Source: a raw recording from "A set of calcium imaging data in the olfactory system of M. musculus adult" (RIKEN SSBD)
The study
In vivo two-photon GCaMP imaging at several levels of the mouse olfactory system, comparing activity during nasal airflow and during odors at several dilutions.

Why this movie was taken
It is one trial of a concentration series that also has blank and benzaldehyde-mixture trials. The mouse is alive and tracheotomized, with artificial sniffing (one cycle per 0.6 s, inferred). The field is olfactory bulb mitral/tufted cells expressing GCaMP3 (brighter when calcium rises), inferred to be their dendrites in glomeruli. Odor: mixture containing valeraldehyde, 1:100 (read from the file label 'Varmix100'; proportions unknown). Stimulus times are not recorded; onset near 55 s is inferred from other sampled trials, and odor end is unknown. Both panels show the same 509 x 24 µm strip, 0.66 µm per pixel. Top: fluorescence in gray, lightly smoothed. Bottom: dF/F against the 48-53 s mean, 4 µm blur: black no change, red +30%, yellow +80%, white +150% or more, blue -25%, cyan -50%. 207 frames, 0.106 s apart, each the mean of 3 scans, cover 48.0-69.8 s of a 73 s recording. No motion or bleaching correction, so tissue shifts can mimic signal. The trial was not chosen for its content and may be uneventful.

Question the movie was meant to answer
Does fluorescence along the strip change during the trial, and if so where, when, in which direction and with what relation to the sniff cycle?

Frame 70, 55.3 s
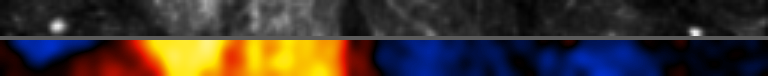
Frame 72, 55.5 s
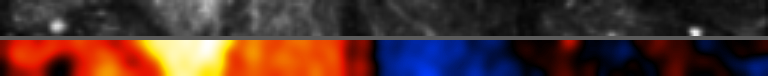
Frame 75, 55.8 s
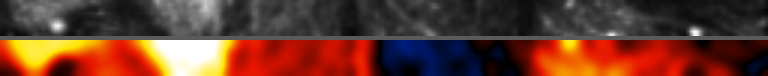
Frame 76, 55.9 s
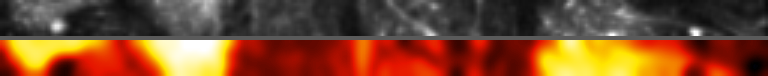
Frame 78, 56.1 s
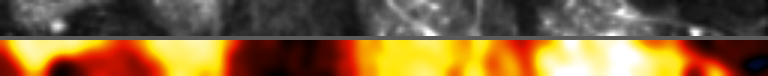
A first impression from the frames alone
The patches said to respond even in the blank trial are recruited last by strong odor. Seen: the left patches rise at 55.1-55.3 s, but the right-hand and central patches wait until about 55.8-55.9 s, roughly one sniff later. From the earlier summary, not visible here: in the blank trial the central patch rises about 50% at 55.7 s and the right-hand patch also rises, while the left patches do not. Established: higher effective concentration or affinity usually shortens response latency. If the blank response were trace odor on very sensitive receptors, those patches should lead here. Inference: they may instead answer a valve or airflow step near 55.7 s, or be held back by inhibition. The movie may then combine an early odor response with a later mechanical or mixed one.

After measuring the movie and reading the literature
Strong odor delays one glomerulus by a sniff
In one mouse, a patch of smell-processing tissue that answered two weak odor trials within the first sniff answered the two stronger ones only on the next sniff; why is untested, and each strength was tried once.

The mechanism cannot be tested here: there are no repeats, valve records, sensory-neuron signals or drug trials. What follows is timing in four odor trials and one blank, in one mouse.

Mitral/tufted dendrites in neighbouring glomeruli share one strip and flicker with the artificial sniff (period 0.599 s). That rhythm is the only clock.

The first reader's observation is correct. With the strongest valeraldehyde mixture two left glomeruli rise at 55.08 and 55.11 s, the right one at 55.63 s and the central one at 55.91 s. The order holds for sub-regions and other thresholds, and the same criterion gives no false onset in 25 region-trials before odor. Tissue drift is at most 0.2 pixel. Averaging three scans smears time by about 0.1 s and cannot make a 0.7 s difference.

The other trials narrow the interpretation. The central glomerulus responds in the first sniff in 2 of 4 odor trials (1:2700 valeraldehyde, 1:8100 benzaldehyde; 55.18 and 55.23 s) and on the next sniff in the other 2 (1:900 and 1:100 valeraldehyde; 55.91 s in both). Its first-sniff signal runs +0.99, +0.42, -0.02, -0.23 from weakest to strongest, a chance order of 1 in 24, or 1 in 6 for valeraldehyde alone. The usual rule is that more odor means an earlier response (PMC4672005), and the right-hand glomerulus obeys it, so the oddity belongs to one patch of the two named.

A step at 55.7 s does not explain this, since the central patch can start half a second earlier. The blank's later response fits a missed inhalation, but the margin is 0.05 s and valve times are unknown.

The best account, at about even odds, is that inhibition in the bulb cancels the first-sniff response at stronger dose. The central patch does fall below all 55 pooled baseline sniffs at 1:100, but only in that 1 of 4 odor trials. Several measurements go against a simple neighbour-driven veto: the right patch dips in the blank while L1 and L2 are silent, and more at 1:900 than at 1:100; the far-left patch dips at the weakest odor; and the left patches are already strong in the weak trials that spare the central one. Receptor-level suppression or slow input is a serious rival (PMC8059884), and trial variation is not excluded, although two trials of nearly equal sniff phase differ by 0.73 s.

Early glomeruli suppressing output cells of later ones is known (PMC12236928), as are non-monotonic dose responses (PMC11908152). What is left is the shift from first to second sniff. The likely source paper (Iwata et al. 2017) was not readable; labels suggest these trials underlie its Figure 6 or S6.

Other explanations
1. Receptor-level inhibition, antagonism or slow sensory input in C at high dose (25%). For: the odors are mixtures; PMC8059884 ties suppressive calcium signals to reduced glutamate input. Against: C later reaches +230% in the 1:100 trial, so it must be transient. Not excluded.

2. Sniff-to-valve phase or trial-to-trial variation, including odor difference (15%). For: one trial per dose, adverse dips listed above, benzaldehyde and valeraldehyde mixed along the dose axis. Against: Val 1:100 and 1:2700 have nearly equal phase (55.44, 55.46 s), yet C onset differs by 0.73 s and its first-sniff residual has opposite sign.

3. Valve, pressure or airflow step near 55.7 s, the first reader's lead alternative (6%). Against: C starts at 55.18-55.23 s in 2 of 4 odor trials; in the blank, C rises at 55.53 and R later. A mechanical input at odor onset could still contribute to the blank response.

4. Trial order, adaptation or line contamination (3%); order is not recorded.

5. Motion, focus, display or averaging artefact (<1%): drift <=0.2 px, static bright bodies, opposite signs in neighbours; averaging 3 scans smears by about 0.1 s, and the 4 µm blur is only in the colour panel.

Blank response: trace odor or airflow; not separable here.

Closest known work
Nearest opened: PMC12236928 (Karadas et al. preprint, passages). Same: early glomeruli suppress M/T cells of later glomeruli, for more than 180 ms; more benzaldehyde suppresses M72 daughter cells; early ranks are kept across dose, later ones change. Differs: identified cells and optogenetic probes. Left as new: one glomerulus going from first-sniff to second-sniff response with dose, here 2 against 2 trials; not seen in the passages read.
- PMC11908152 (passages opened). Same: non-monotonic dose responses of M/T glomeruli through interglomerular inhibition, most in sensitive ones. Differs: passages concern size, not first-sniff timing.
- PMC4672005 (opened). M/T latency against dose; population rule is ordinary, low dose delays by ms.
- PMC8059884 (opened). Facilitating or suppressive input over successive inhalations, depending on dose; supports rival 1.
- PMC6597857 (opened). Artificial inhalation, inhalation-linked suppression, including to clean air; passages give no dose effect on timing.
- PMC13116878 (opened). Airflow-evoked sensory responses in about 50% of glomeruli.
- PMC7335155 (abstract only). Antagonism at sensory neurons.

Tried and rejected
- Step at 55.7 s as the cause of late C: rejected, C starts 0.4-0.5 s earlier in the two weak-odor trials.
- C dip as an ordinary sniff trough: trough values are not unusual (baseline -23% at frame 63); the missing peak is.
- Dips as specific evidence for inhibition by active neighbours: not upheld, since R dips in the blank and FL at Bz 1:8100.
- Both late patches alike: rejected; R shortens with valeraldehyde dose, C lengthens.
- Bz 1:8100 R onset at 54.97 s: not trusted, it creeps up before the odor.
- Gamma choice: no effect on C onset frame or order of trials.
- Motion, duplicates, saturation: rejected.

